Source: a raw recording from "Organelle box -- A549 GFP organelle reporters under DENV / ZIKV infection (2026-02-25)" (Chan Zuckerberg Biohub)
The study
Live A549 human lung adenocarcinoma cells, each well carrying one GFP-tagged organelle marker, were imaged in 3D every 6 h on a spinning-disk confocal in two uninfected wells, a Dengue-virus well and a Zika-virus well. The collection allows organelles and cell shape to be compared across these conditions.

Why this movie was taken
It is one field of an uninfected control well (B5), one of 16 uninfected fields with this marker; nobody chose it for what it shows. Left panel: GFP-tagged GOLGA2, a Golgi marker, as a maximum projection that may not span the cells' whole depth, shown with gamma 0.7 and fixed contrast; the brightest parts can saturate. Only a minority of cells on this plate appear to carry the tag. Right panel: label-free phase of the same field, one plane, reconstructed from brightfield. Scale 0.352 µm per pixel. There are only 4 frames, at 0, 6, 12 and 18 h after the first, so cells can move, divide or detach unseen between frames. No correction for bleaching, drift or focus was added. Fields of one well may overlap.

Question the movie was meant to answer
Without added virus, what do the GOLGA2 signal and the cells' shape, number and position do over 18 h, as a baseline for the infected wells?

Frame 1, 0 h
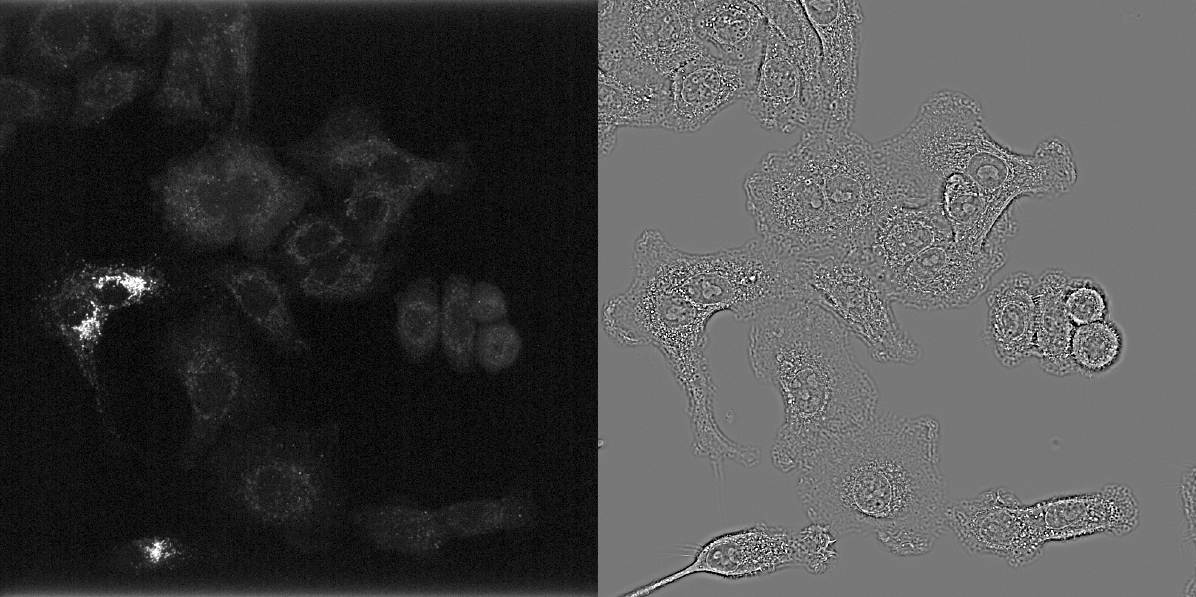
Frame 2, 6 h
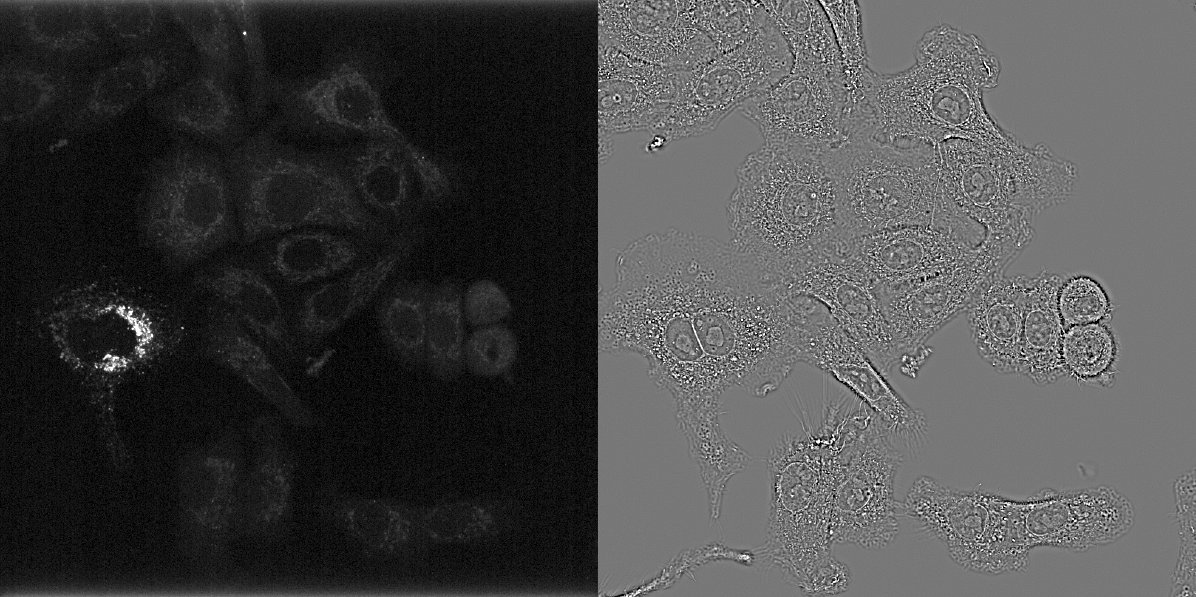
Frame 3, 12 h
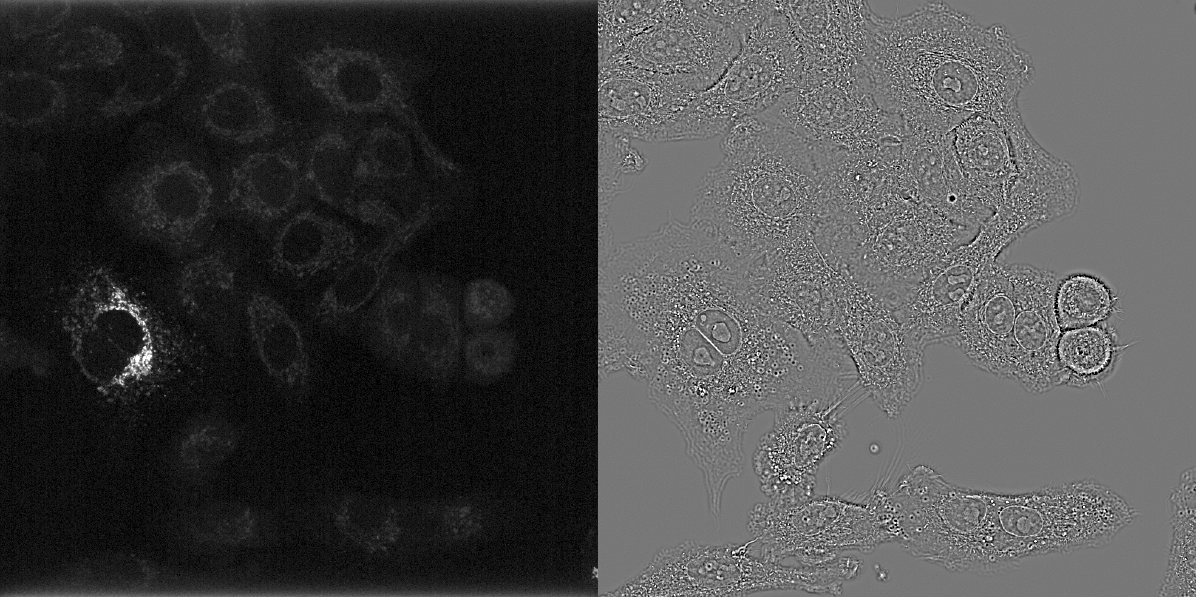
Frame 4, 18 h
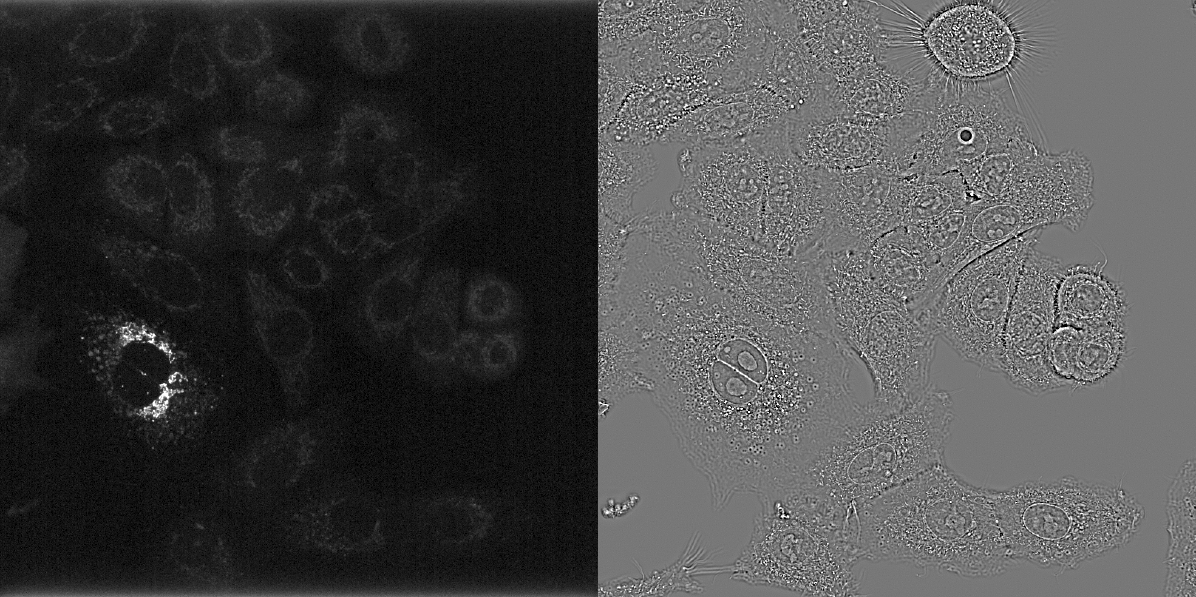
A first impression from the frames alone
One cell's GOLGA2 goes from two clusters to a shared arc and back to two masses, with no visible mitosis. Seen: at 0 h each nucleus has its own dense GOLGA2 cluster. At 6 and 12 h the signal forms an increasingly continuous arc around the paired nuclei. At 18 h two dense masses stand apart with a gap between them, while both nuclei remain intact with nucleoli. Established: mitosis disperses the Golgi, and Golgi ribbons can spread around the nucleus or separate during S/G2. Inference: a cell with two nuclei may have two microtubule-organising sites that share one ribbon when they are close and pull it apart when they separate. Cell-cycle progression or over-expressed tag could also explain it. In an uninfected cell, this warns against reading Golgi splitting as a viral effect.

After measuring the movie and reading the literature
Golgi of one two-nucleus cell joins once
In one uninfected cell with two nuclei, the brightly tagged Golgi appeared as two masses at 0, 6 and 18 hours and as one joined arc only at 12 hours, while the cell kept two intact nuclei; why it joined and parted was not tested.

Most human cells keep one Golgi ribbon beside the nucleus. The question was whether one cell with two nuclei joins its Golgi and parts it again, and why. The why cannot be tested here: centrosomes, cell-cycle stage, depth and the hours between frames are missing.

Seen: one cytoplasm holds two nuclei in all 4 frames, pressed along a straight line from 6 h. A small satellite nucleolus marks the same nucleus at 6, 12 and 18 h, so a division in that time is very unlikely. At 0 h the nucleoli differ, and continuity rests on cell shape.

The Golgi is in two masses in 3 of 4 frames and one in 1 of 4, over most thresholds. The bridge is 0.08, 0.10, 0.46 and 0.06 of the bright level at 0, 6, 12 and 18 h. The reader's joined arc at 6 h is therefore not confirmed, though the 6 h masses do meet at the lowest threshold. At 18 h the break is mostly a few µm wide, within an arc around the nuclei.

The reader's mechanism is not supported. Nuclei, a stand-in for organising sites, do not part: their hand-fitted distance falls from 14.2 µm at 6 h to 12.4 at 12 h and about 9 at 18 h. After 6 h the masses are not one per nucleus. My own further idea, that masses turn with the nuclei, was tested and dropped: the best shift had the wrong sense in 2 of 3 steps.

Comparison: at low thresholds 0 of 16 hand-picked frames from about 7 bright cells split, and 0 of 7 frames from two dim multinucleate cells. The two-mass state is thus unusual among the cells I counted, but they were chosen by eye and their nuclei were not scored, so it cannot be tied to having two nuclei.

Nearest known work is PMC7290758, which I opened in part: Golgi in RPE1 cells spreads along the nuclear rim and later gathers into two complexes before mitosis. Cell-cycle change could give the 12 to 18 h step, but two masses already exist at 0 and 6 h. PMC4441491 shows two Golgi stacks with separated centrosomes in mutant cells. What is left is one binucleate cell's series.

The projection could have produced part of this: missing planes could hide a bridge, and overlap could fake the one at 12 h. My best reading, at about even odds, is ordinary ribbon remodelling. For the infected wells the lesson is only that 1 uninfected cell had a divided Golgi.

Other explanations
1. Cell-cycle progression, about 0.2. For: rim spreading at S/G2 then two compact Golgi complexes before mitosis is described live; fits 12 to 18 h. Against: two masses already at 0 and 6 h; no rounding; hand-fitted nuclear area flat at 163-200 µm². No cell-cycle marker, so untested.
2. Two organising sites share a ribbon when close and part it when apart (the reader's idea), about 0.1. For: separated centrosomes can go with two Golgi stacks in mutant RPE1 cells; the brightest two-mass cell is the binucleate one (1 cell). Against, using nuclei as stand-ins: they are not farther apart at 18 h than at 12 h, and after 6 h the masses are not one per nucleus. Centrosomes themselves were not imaged.
3. Projection: omitted planes could hide a bridge at 6 or 18 h, and overlap in depth could fake one at 12 h. About 0.15; untestable here.
4. Unseen division: below 0.03 for 6-18 h, since nucleoli persist; less secure for 0-6 h.
5. Tag over-expression: bright cells elsewhere are mostly one mass, which speaks against brightness alone; not excluded. About 0.05.

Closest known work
PMC7290758 (passages opened), nearest: in RPE1 cells the Golgi is compact in G1, spreads along the nuclear envelope in S/G2 and gathers into two compact complexes shortly before nuclear envelope breakdown, in live 3D imaging. Same: rim-arc and two-mass states before mitosis. Differs: other cell line, frames minutes apart; passages read do not describe binucleate cells.
PMC4441491 (passages opened): C-Nap1 knockout RPE1 cells with separated centrosomes can show two distinct Golgi stacks. Differs: mutant, centrosomes measured.
PMC10941482 (passages opened): blocking Golgi unlinking and forcing mitosis gives binucleate cells. Differs: Golgi as cause, not its later behaviour.
PMC8834581 (keyword-searched only, no match): review of Golgi and centrosome.
PMC8648732 (not opened; abstract only): dengue and Zika replication and a Golgi stress response, GM130 as marker.
Left as new: one binucleate A549 cell's two-two-one-two series at 6 h spacing.

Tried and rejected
Co-turning of masses with nuclei: first inferred from hand-set axes, then tested with polar profiles and not supported. The hand-set axes themselves disagree from 0 to 6 h: masses turn about -10 degrees, nuclei about +26. Saturation as cause: under 1% of pixels. Threshold and smoothing swept; exceptions are listed in the details. A first run on the comparison cells had its regions about 32 pixels too low, as its picture showed, and its bright-cell counts are discarded; regions were corrected and rerun. Those regions were chosen by eye and favour compact-looking cells, so the comparison gives no rate. Nuclear ellipses are by hand. Ten searches found no direct description of live Golgi splitting in binucleate cells; they cover titles and abstracts of open papers only.

